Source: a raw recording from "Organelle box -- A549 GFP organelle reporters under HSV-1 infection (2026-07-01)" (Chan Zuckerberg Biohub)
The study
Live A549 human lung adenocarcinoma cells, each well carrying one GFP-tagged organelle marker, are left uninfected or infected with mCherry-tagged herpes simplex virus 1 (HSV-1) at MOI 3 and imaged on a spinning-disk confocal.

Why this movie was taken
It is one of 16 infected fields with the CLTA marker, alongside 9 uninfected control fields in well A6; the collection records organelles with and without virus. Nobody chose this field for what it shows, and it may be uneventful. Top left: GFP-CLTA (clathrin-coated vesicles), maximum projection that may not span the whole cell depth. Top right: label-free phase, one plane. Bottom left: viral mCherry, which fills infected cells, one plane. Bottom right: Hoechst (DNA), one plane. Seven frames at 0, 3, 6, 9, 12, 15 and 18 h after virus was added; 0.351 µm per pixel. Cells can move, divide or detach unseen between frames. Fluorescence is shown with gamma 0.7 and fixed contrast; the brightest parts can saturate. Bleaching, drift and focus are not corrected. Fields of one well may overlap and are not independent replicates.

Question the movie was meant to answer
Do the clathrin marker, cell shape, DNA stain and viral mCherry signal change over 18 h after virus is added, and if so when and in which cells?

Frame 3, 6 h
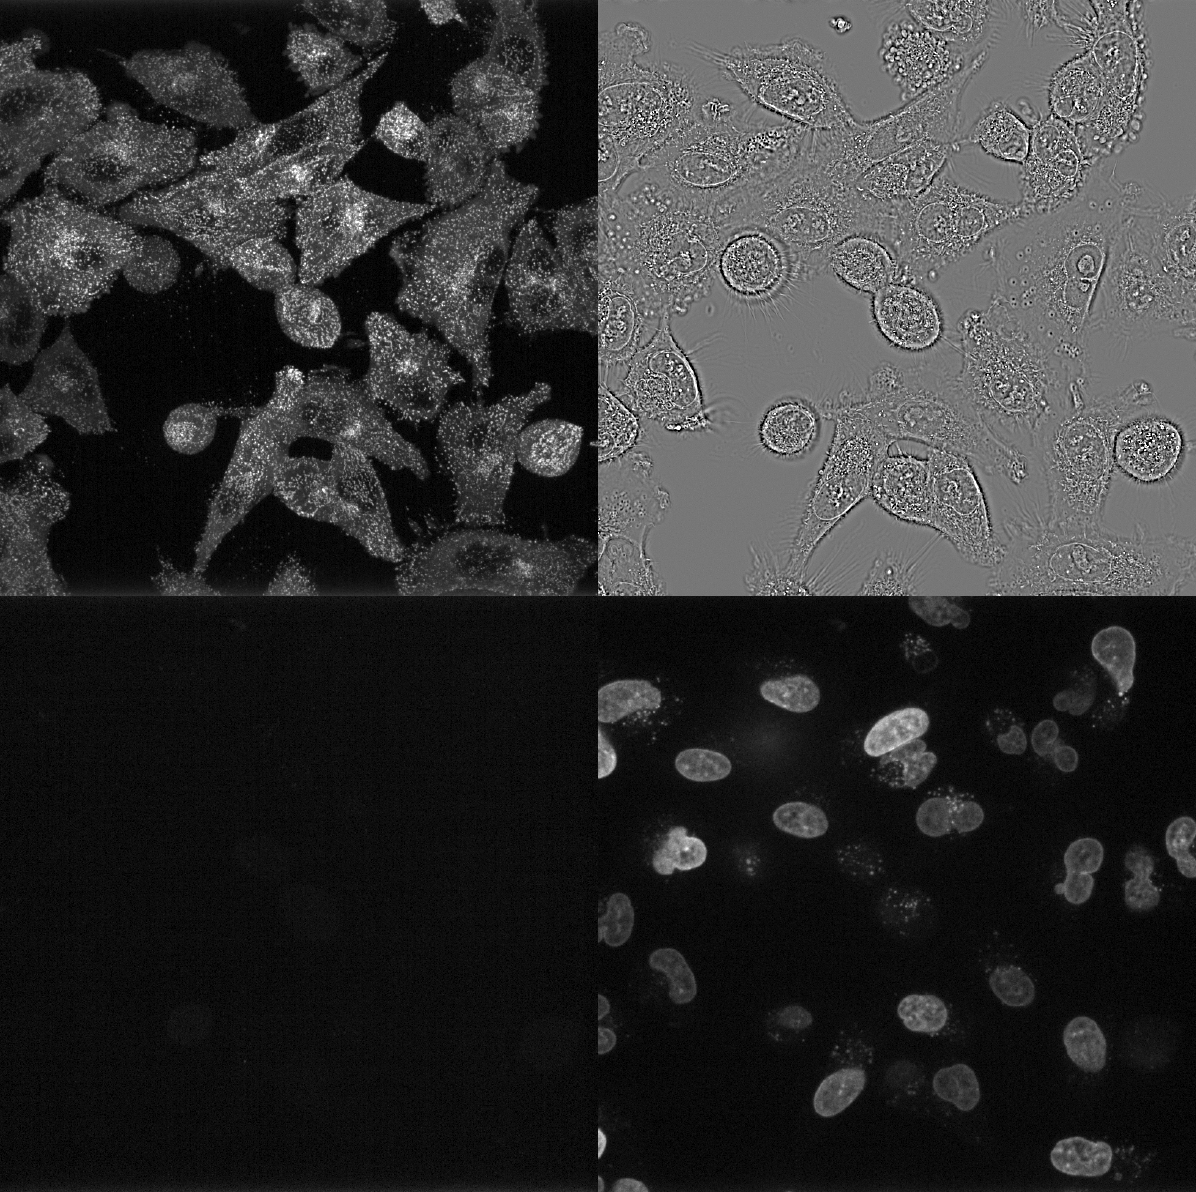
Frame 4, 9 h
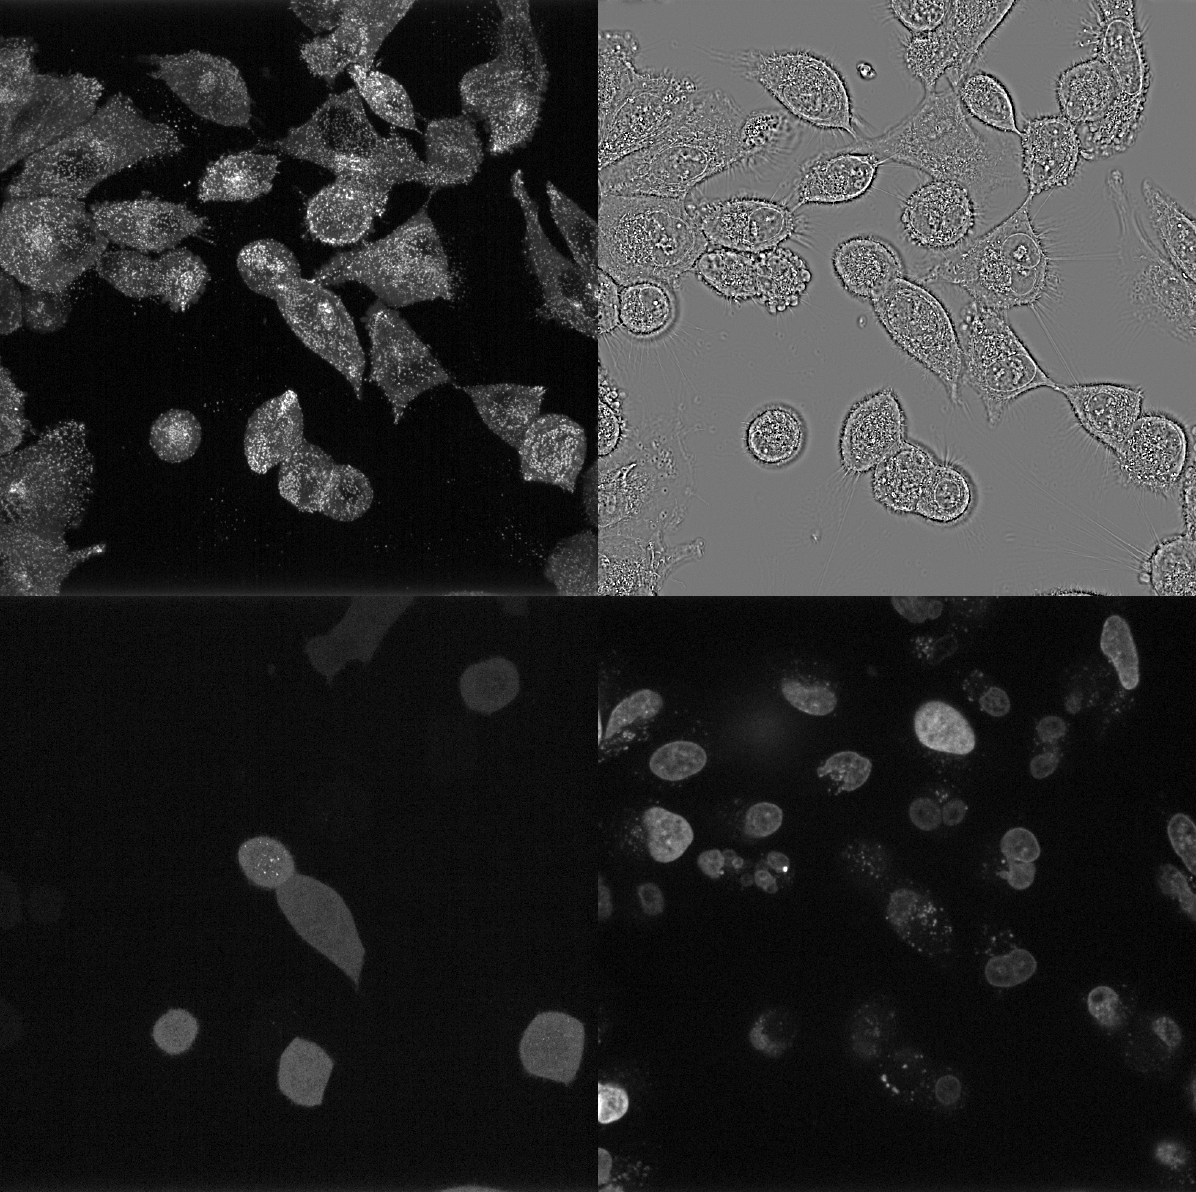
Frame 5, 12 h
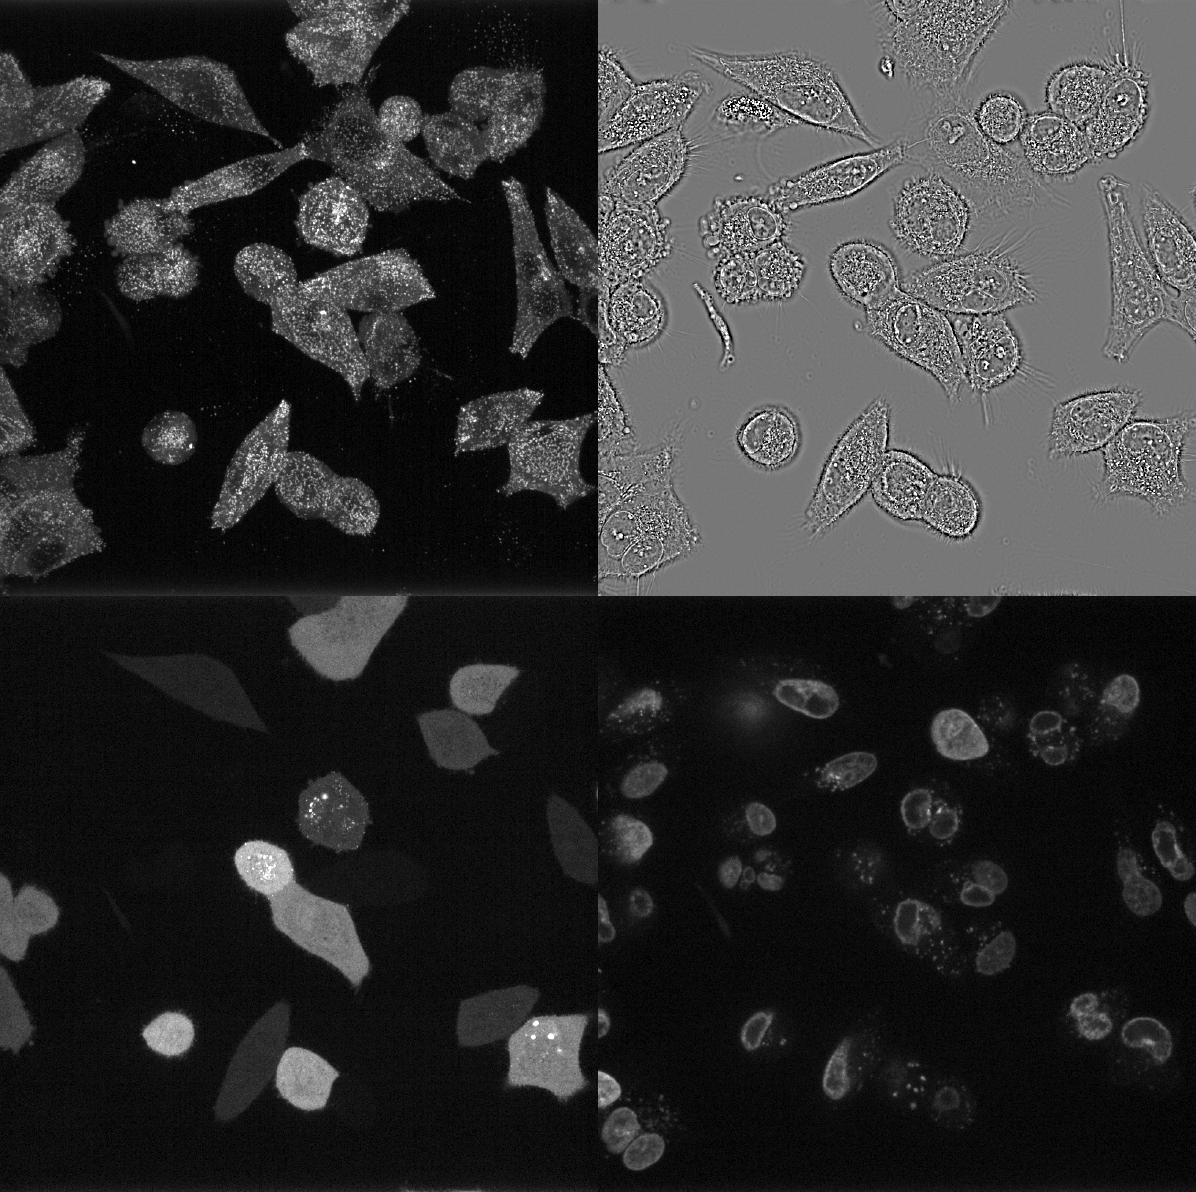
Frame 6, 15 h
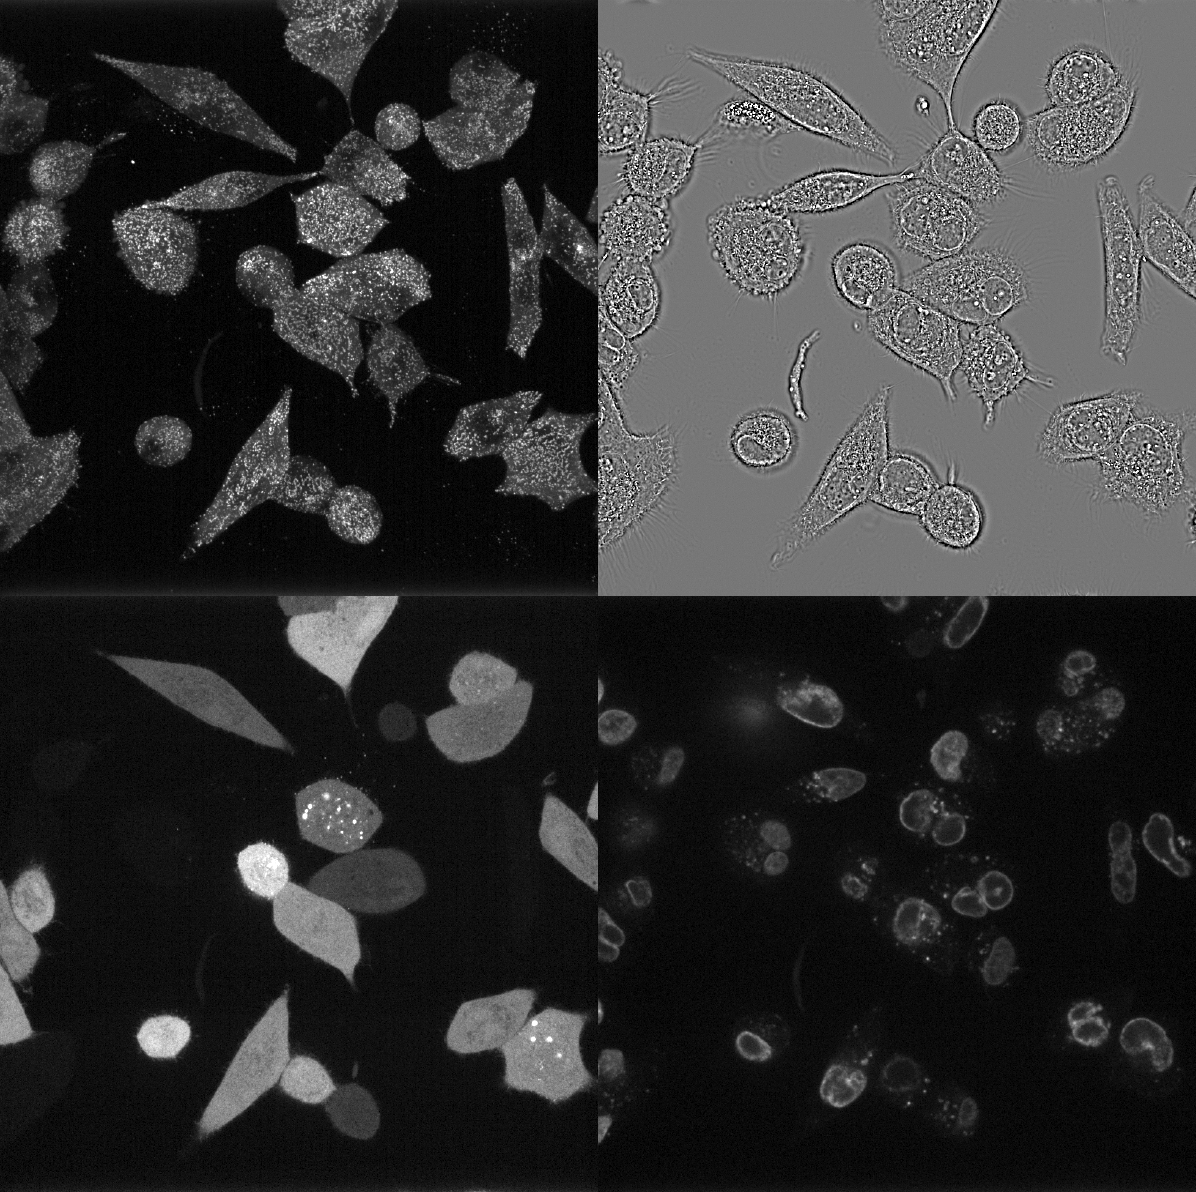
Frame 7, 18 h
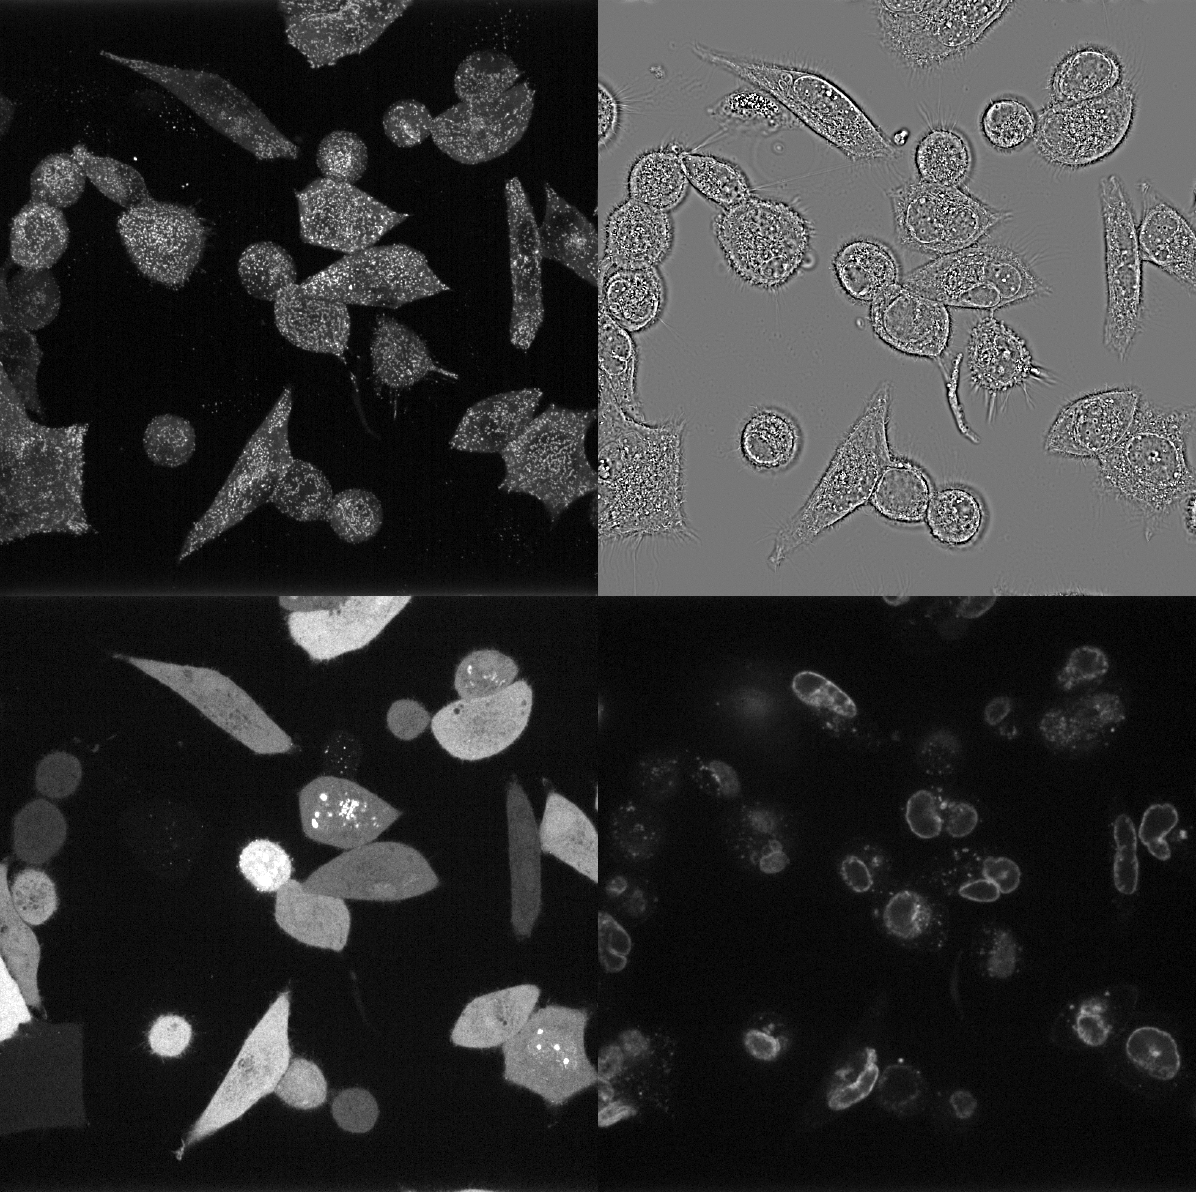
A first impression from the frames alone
Retraction is nearly synchronous across the field, but reporter onset is spread over at least 9 h. Seen: most of the sheet has begun rounding or tapering by 6 h, when mCherry is at most at the edge of detection. Reporter then appears cell by cell from 9 h to 18 h. The right trio cell is already round with background mCherry at 9 h, shows a trace at 12 h and is clear at 15 h. The small cell near the top is round at 12 h and positive only at 15 h. Known: HSV-1 tegument and immediate-early proteins act before late genes are expressed. Inference: the shape change may follow an input-virion, immediate-early or shared-medium cue, whereas reporter timing follows replication pace in each cell. A slow or late reporter could produce part of the same gap.

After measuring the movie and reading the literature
Virus-exposed cells retract before many glow red
After herpes simplex virus is added, lung cells begin to pull in between 3 and 6 hours, and most of the cells that look retracted at 6 hours show no detectable red viral label yet, but they do not all retract together, and cells that retract earlier tend weakly to turn red earlier.

The tests that would settle the cause cannot be run here: there is no mock inoculum, inactivated virus, conditioned medium or early-protein stain. What can be measured is when cells change shape and when each becomes detectably red.

Retraction is real and seen only in the infected well. In the main movie covered area falls from 0.76 at 3 h to 0.61 at 6 h and 0.34 at 18 h, while cells in two of two control fields keep spreading. All three other infected fields opened behave the same, but they share one well.

Many cells retract before mCherry is detectable. In a second field, 12 of 13 cells with retracted texture are reporter-negative at 6 h, and 12 of 17 at 9 h. In the main movie 3 of 8 compact cells are negative at 6 h and 6 of 12 at 9 h. Both cells named by the first reader check out.

Retraction is not nearly synchronous. Outlined areas span 233-1300 square micrometres at 6 h (17 cells), and one cell is flat at 12 h and round only at 18 h. Three-hour steps can make a staggered process look like one.

Nor is shape clearly independent of reporter. Three to five compact cells are already faintly red at 6 h, depending on the noise estimate. Cells more retracted at 6 h tend to turn red earlier: rho about -0.6 in the main movie (17 cells) and -0.42 to -0.54 in the second field (19 cells). Evidence against this link must be stated too. In the main movie it is not significant without already positive cells at the z>4 threshold, it is weaker or absent at 9 h, and the shift test supports it in two of four fields. It could also be partly optical, since mCherry is one plane, although three equally round cells are dark at 6 h.

The best reading is ordinary cytopathic effect, staggered between cells, that starts before the reporter is detectable and with a variable lag (about 0.60). Cell autonomy and the viral stage responsible are untested. A shared or incoming-virion cue remains possible (about 0.22): one cell is compact from 6 to 12 h before turning red at 15 h, and another stays dark to 18 h.

The nearest paper opened, PMC7948757, already reports that shape changes begin before the late gC-mCherry reporter and that rounding accompanies it, with wide cell-to-cell variation. Unsynchronised mCherry onset is also known. What is left is a count of dark retracted cells in A549. It is a useful caution when mCherry is used to decide which cells are infected, not a new phenomenon.

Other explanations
1) Shared cue (input virions, medium, secreted factor, lost neighbour contacts), independent of each cell's replication. For: many retracted cells are dark; the 9 h link to onset is weak; I stays dark to 18 h. Against: retraction spread from before 6 to after 12 h beside flat cells; 6 h association with onset in two fields. A staggered response to a shared cue would also fit. Not excluded: A6 is not described as mock-inoculated. About 0.22.
2) Well-level handling effect unrelated to virus. For: a single infected well. Against: progressive, no recovery, all four fields. About 0.06.
3) Optical: round cells fill the single mCherry plane, so dim signal shows sooner. This rival concerns only the 6 h association. For: signal near noise. Against: equally round cells are dark at 6 h, e.g. the cell at (155,262) z 1.0, the left-edge cell z 0.1, and O z 1.6, though O has the brightest GFP of those tested, which also argues against bleed-through. About 0.2 that it explains most of that association.
4) Mitosis: the (155,262) cell may be mitotic (a pair is nearby at 9 h). As main cause about 0.02.
Remainder: unknown.

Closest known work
NEAREST: PMC7948757 (opened, passages). Dual reporter HSV-1 (eYFP-ICP0, late gC-mCherry) in HFF: cells start to round in stage 3, when gC-mCherry appears; changes 'seem to be initiated during stage 2', before gC; stages vary widely between cells. Same: shape change begins before or with a red reporter, staggered. Different: fibroblasts, known late reporter, staged snapshots. Left as new: only a per-cell count of retracted, reporter-negative A549 cells at 3 h steps.
PMC5671993 (opened, passages): mCherry HSV-1 in Vero, MOI 5; onset varies by more than 3 h, mostly 100-300 min. Same: unsynchronised onset. Different: faster, no shape in the passages read.
PMC6570482 (opened, passages): ICP4-YFP in fibroblasts; variable initiation and abortive cells. No rounding in the passages read.
PMC6249643 (opened, passages): HSV-1-GFP in HeLa, MOI 10; CPE from 8-10 h. No shape-reporter lag.
PMC10317221 (opened, passages): delta-22 HSV-1 makes reporter without rounding in fibroblasts; authors attribute CPE to late protein levels. Bears against a purely input-virion cause, and also against a purely early one.
PMC3698045 (abstract only): A549 with GFP HSV-1, phase and fluorescence.

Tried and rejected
Watershed areas failed in crowded regions; replaced by hand-drawn, unblinded outlines, then checked with outline-free discs. Blob areas depend on threshold. Outline-mean mCherry of F at 9 h (6.5) is contaminated by its neighbour; centre disc 0.8. Hoechst tracks onset (rho 0.77), but one plane and changing cell height make it unusable as an infection marker. W's 18 h link is a long jump and not relied on.
RAW DATA: the GFP maximum projection outlines the widest footprint, so it cannot create area loss, and phase (one plane) shows the same change. Single-plane mCherry can delay detection in flat cells. Gamma and 8-bit reduction limit sensitivity, so 'negative' means undetected. Three-hour steps can make staggered events look synchronous. Contrast is fixed; mCherry background rises only about 12 to 14.6 levels. Searches for UV-inactivated or immediate-early rounding found no direct match.

